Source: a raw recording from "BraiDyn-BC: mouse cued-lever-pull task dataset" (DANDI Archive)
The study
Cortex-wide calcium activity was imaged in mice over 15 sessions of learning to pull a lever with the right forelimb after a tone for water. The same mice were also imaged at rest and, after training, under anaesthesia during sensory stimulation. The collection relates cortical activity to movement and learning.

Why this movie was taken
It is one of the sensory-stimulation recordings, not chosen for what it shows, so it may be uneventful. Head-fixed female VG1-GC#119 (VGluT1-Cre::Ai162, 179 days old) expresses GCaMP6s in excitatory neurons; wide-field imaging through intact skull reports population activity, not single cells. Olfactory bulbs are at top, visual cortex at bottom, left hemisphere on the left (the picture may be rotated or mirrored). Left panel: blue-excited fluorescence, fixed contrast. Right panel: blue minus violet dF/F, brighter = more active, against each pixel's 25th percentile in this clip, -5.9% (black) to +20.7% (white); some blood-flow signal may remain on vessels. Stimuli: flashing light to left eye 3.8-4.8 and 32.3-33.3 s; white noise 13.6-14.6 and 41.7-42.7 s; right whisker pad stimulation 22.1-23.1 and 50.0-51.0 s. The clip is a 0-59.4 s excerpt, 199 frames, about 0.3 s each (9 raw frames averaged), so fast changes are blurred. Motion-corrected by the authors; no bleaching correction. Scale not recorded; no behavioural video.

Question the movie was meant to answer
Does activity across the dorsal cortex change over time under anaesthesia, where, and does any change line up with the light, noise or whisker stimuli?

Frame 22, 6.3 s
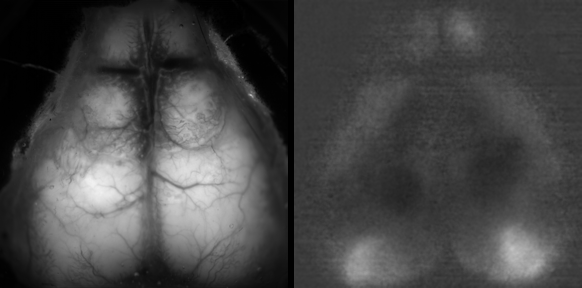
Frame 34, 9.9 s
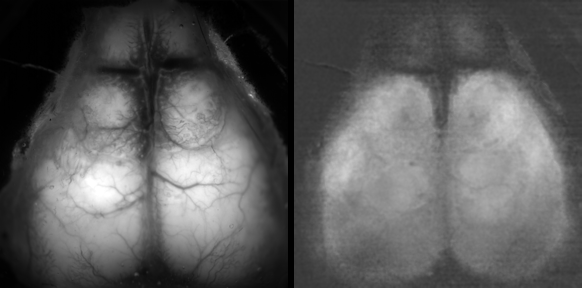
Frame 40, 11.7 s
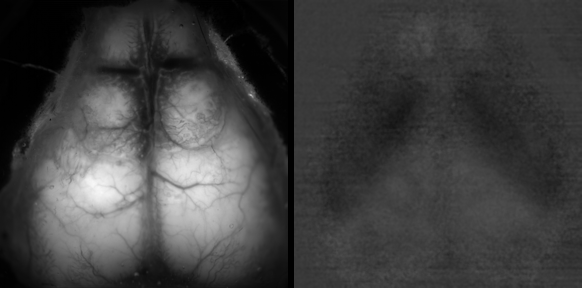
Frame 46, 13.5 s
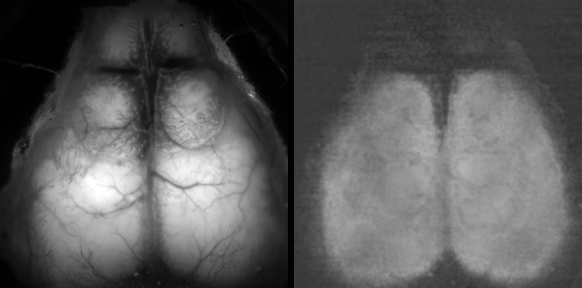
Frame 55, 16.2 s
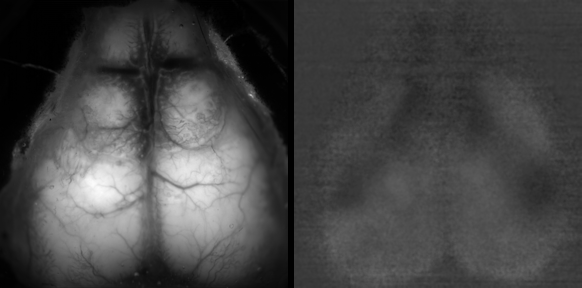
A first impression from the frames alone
Visual cortex keeps or renews local activity 1.5-2 s after each flash, whatever the rest of the cortex is doing. Seen: at 6.3-6.6 s two compact posterior foci stand alone over a nearly silent cortex. At 34.8-35.4 s similar paired foci, again stronger on the right, brighten again after the flash has ended. Both are clear about 2.5-3 s after light onset. The first flash met a draining up state and the second a down state, so the early spread differs but the late local component returns. Established: crossed retinal input favours right visual cortex for left-eye light, and GCaMP6s decays over about a second, so decay alone should not produce a renewed rise. Inference: local reverberation, thalamocortical rebound or an off response holds visual circuits active while neighbouring cortex is in a down state. A weaker one-sided left posterior focus at 27.9 s without light shows that lingering visual activity is not exclusive to flashes.

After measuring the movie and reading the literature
Visual cortex outlasts light flash by two seconds
In two of three anaesthetised mice (six of eight flashes), a small patch of visual cortex stayed active for about one and a half to two seconds after a one-second flickering light to the left eye ended, usually on both sides of the brain and often while the surrounding cortex went quiet.

Why visual cortex stays active cannot be settled here: every light train lasts 1 s, so an off response and an onset-locked echo look alike, and neither eye nor thalamus was controlled. What can be settled is whether the late focus is there.

It is, in 6 of 8 flashes and 2 of 3 anaesthetised mice. In the main movie, paired posterior patches, brighter on the right, stand out 2.5-2.8 s after each onset, well after the light has ended. Their late contrast, 3.5-4.7 % dF/F, exceeds every sham window (max 1.2-1.4); noise and whisker stimulation do not evoke it. The same mouse a day earlier shows it after both flashes, also with positions transferred from the main movie. Matching shams for the level and slope of cortical activity does not remove it in this mouse. Mouse #124 shows it twice on the right and once on the left, amid frequent spontaneous foci. Mouse #66 does not show it reliably; its early light response is not above sham either, so it is a poor control.

The signal is probably neural. The blue image alone carries the same contrast, and cortex falls with a time constant below 1 s while the patch stays bright. Averaging to 0.3 s, baseline choice and excerpting cannot create a flash-locked focus, though two flashes per clip say little about frequency.

The first reader's wording is too strong in part. 'Keeps' holds. 'Renews' does not hold in this movie: the first response is held rather than rising late, and the second rises together with a new up state. A rise against falling cortex occurs in 2 of 6 responding flashes, both in the other session, and only one has a clear dip first. 'Whatever the rest of the cortex is doing' rests on few flashes, and an anterior-lateral rim was active too. Nor is it the strongest local event in each record: spontaneous foci elsewhere are as strong, so only position and timing mark it.

Recurrent or corticothalamic activity is a plausible cause, but untested; stray light could explain the left patch.

The source paper averages the first 2 s after onset and reports right visual cortex. The nearest known result is the delayed flash response of awake mouse V1, from about 0.4 s to 2 s (PMC4537103). That work saw no evident late field response to flashes over 200 ms. What is left as new is modest: a late, mostly bilateral focus after a 1 s flicker under anaesthesia, visible against slow waves, which I did not find in ten searches. Aligning all flashes of the 25 mice would settle its frequency.

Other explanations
Probabilities overlap.
1. Off response or retinal after-activity (about 35 %). For: peaks 1.5-1.9 s after light end in #119. Against: slow for a classic off response. Untested: flash duration not varied.
2. The flash starts an up state that visual cortex simply leaves last (about 20 %). For: main flash 2 rises with cortex. Against: state-matched shams in #119 never leave such foci (max 1.79 against 2.93-4.89).
3. Blood-flow residue or violet overcorrection (about 5 %). For: 2.5 s suits a vascular delay. Against: blue-only contrast is as large; implied violet about 1 % at most. Violet itself was not available, only inferred.
4. Slow GCaMP decay alone (about 5 %). For: in main flash 1 the focus never rises late. Against: cortex falls much faster at the same time.
5. Chance coincidence with spontaneous foci (about 3 % in #119, higher in #124, where sham maxima are 3.2 right and 4.1 left).
6. Left focus from stray light in the right eye, instead of callosal or ipsilateral input: untested, cannot be excluded.
7. Processing: 0.3-s averaging blurs but cannot move activity 2.5 s; the per-pixel 25th-percentile baseline can add a fixed offset, not a flash-locked change; two flashes per clip is a small excerpt and could mislead about frequency.

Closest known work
Nearest: PMC4537103 (Funayama 2015, passages opened). Same: a flash evokes an early V1 response, then a delayed one from about 0.4 s lasting to about 2 s, seen by patch clamp, field potential, calcium imaging and voltage dye; reverberation or thalamic rebound proposed. Differs: awake mice, 17-50 ms grating flashes, contralateral eye; no evident late field response for flashes over 200 ms. Left as new: anaesthesia, a 1 s flicker, later peak, both hemispheres, seen against slow waves.
PMC5429040 (passages opened): same laboratory; delayed response lasting seconds, used to induce plasticity in awake mice.
PMC9722264 (passages opened): wide-field imaging, isoflurane or medetomidine; flash responses are confined or wave-like by state; passages read describe no late local focus.
PMC3704866 (abstract opening only): up-state onset and offset in anaesthetised rat V1, not flash after-activity.

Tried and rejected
Violet or haemodynamic origin (unlikely: blue-only trace). Indicator decay (unlikely). Circular choice of focus position (checked by centre transfer in #119 only; centres in #124 and #66 were chosen from flash windows). Cortical state (state-matched shams).
Against my reading: strongest local contrast anywhere in cortex does not separate flash from sham in #119 (3.6-3.8 against sham 95th percentile about 4), because spontaneous foci occur elsewhere; only the posterior right position is specific, 6 of 6 responding flashes. In #124, 7 of 198 circular shifts beat the real timing; four are 0.3-0.9 s, three are 29.4-29.7 s, near the 30.6 s flash interval. In #66, 32 of 198 beat it. #66 is not a clean negative: early posterior-minus-anterior change was not above sham (5th-70th percentile), yet left late contrast at its first flash (2.31) exceeded state-matched shams (1.55), not all shams (2.49). The early response is also weak for main flash 1 (right 84th, left 29th percentile).
Awake movie: large local contrast without light (max 4.7-6.8); centres not registered, not comparable. First focus script failed and was rerun.

